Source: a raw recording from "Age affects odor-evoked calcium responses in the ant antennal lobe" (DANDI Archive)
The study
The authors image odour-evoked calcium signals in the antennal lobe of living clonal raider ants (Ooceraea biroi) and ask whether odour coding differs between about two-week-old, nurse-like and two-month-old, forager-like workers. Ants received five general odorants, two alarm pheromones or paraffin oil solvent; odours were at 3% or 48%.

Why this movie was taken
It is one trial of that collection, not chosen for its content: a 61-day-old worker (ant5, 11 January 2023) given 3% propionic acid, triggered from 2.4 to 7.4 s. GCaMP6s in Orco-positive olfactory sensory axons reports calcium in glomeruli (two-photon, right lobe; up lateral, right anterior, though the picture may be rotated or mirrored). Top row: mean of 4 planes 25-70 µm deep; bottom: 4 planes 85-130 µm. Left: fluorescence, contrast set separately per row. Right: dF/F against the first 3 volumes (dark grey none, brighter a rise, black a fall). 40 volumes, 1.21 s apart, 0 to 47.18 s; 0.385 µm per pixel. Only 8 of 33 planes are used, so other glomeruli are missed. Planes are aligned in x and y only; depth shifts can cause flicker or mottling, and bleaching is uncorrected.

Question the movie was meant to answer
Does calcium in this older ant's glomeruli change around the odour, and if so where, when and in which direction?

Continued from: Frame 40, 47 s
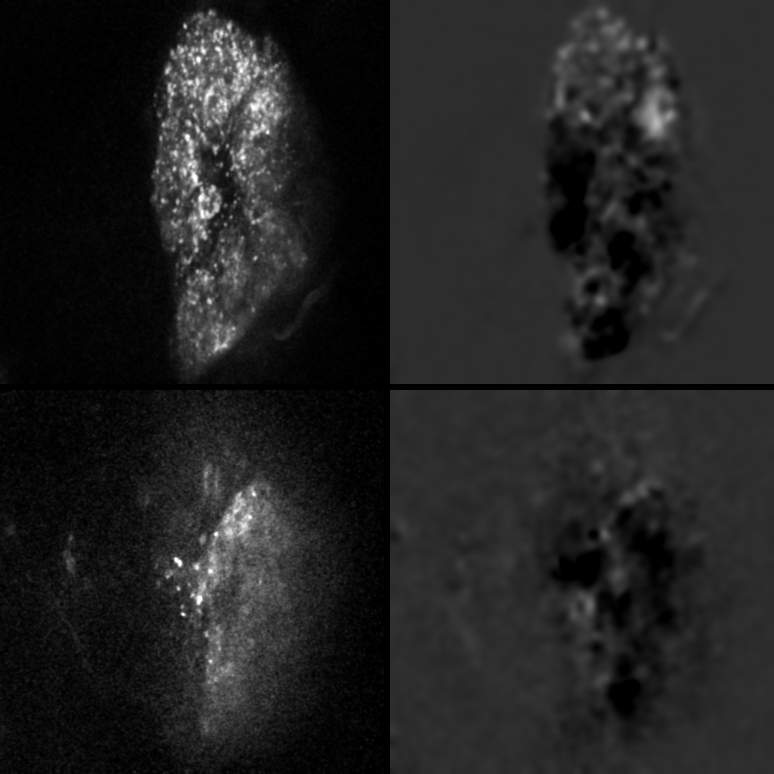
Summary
Orco-positive olfactory sensory neurons carry odour signals from the antenna into glomeruli, where firing admits calcium into their terminals and brightens GCaMP6s. This reports input to the lobe, not projection-neuron output. At rest (0-1 s), terminals fill the shallow lobe as speckled neuropil with several rimmed glomeruli. During the odour (2.4-7.4 s), mottling grows but no glomerulus fills with calcium as a unit; much of the mottling collapses by 8 s, so it was largely movement.

Slow changes follow. Signal begins to fall posterior to the central ring of terminals and in the medial glomerulus during the pulse and keeps falling afterwards. From about 17 s an anterolateral glomerulus brightens, fills by about 28 s to roughly 70% above baseline in its brightest part, plateaus, and starts to decline after 42 s. Deeper, axons or terminals appear beside the posterior cluster at 22 s as neighbouring neuropil dims, and fine fibres come into focus near 42 s while the medial glomerulus partly recovers; most of this reverses from 44 s. The deep and medial changes suit a lobe shifting in depth, with some bleaching. The anterolateral rise does not step with those shifts and is probably calcium.

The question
Probably yes, but late. No whole glomerulus rises during the pulse. One anterolateral glomerulus, about 14 µm across by 23 s, begins to rise about 14 s after the valve opened (17, 19, 28 and 47 s). The same glomerulus rises with the same onset in a second 3% propionic acid trial of this ant, and dims slightly in its ethylpyrazine trial. That repetition is hard to explain by drift, though two trials without a solvent control do not prove the link.

Falls are harder to read. The medial fall also occurs with ethylpyrazine, so movement or bleaching suffices. The patch posterolateral to the central ring is about 16% down by 7 s, about 36% down at its deepest, and partly recovers after 40 s; it repeats with propionic acid but is shallower and shorter with ethylpyrazine, so odour-linked suppression is possible. The posteromedial patch falls by half, eases, then falls again, and was not matched in the second trial. Movement could hide weaker responses, and 25 of 33 planes are unseen.

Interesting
1. The anterolateral response starts about 9 s after odour offset and lasts at least 30 s (calcium: fairly confident; cause of delay: a guess). Propionic acid may arrive and clear slowly, as carboxylic acids do in other olfactometers [PMC5579735], or the neurons may fire after offset, as some fly sensory axons do [PMC5960692]. Recording odour concentration at the antenna, with solvent trials and a calcium-insensitive reference fluorophore, would separate these from each other and from displacement.

2. The posterolateral patch loses signal early in both propionic acid trials. Lateral inhibition of tonically active terminals could do this, but so could a repeatable tilt (low to moderate confidence). Blocking GABA receptors while following it through all 33 planes would test it.

3. Several glomeruli have bright rims and dim cores at rest. Sensory axons may end mainly in an outer shell, as in most honeybee glomeruli, whose cores lack them [PMC3807565]. The rims are clear; the arrangement here is a guess, since resting calcium or indicator level also sets brightness. Co-labelling axons, synapses and projection neurons would test it.

4. Fine branching fibres near the deep posteromedial border come into focus around 42 s, and a faint one remains at 47 s. They may be Orco-positive axons running outside the main neuropil (low confidence). Tracing them in a full-depth stack, with antennal backfills, would identify them.

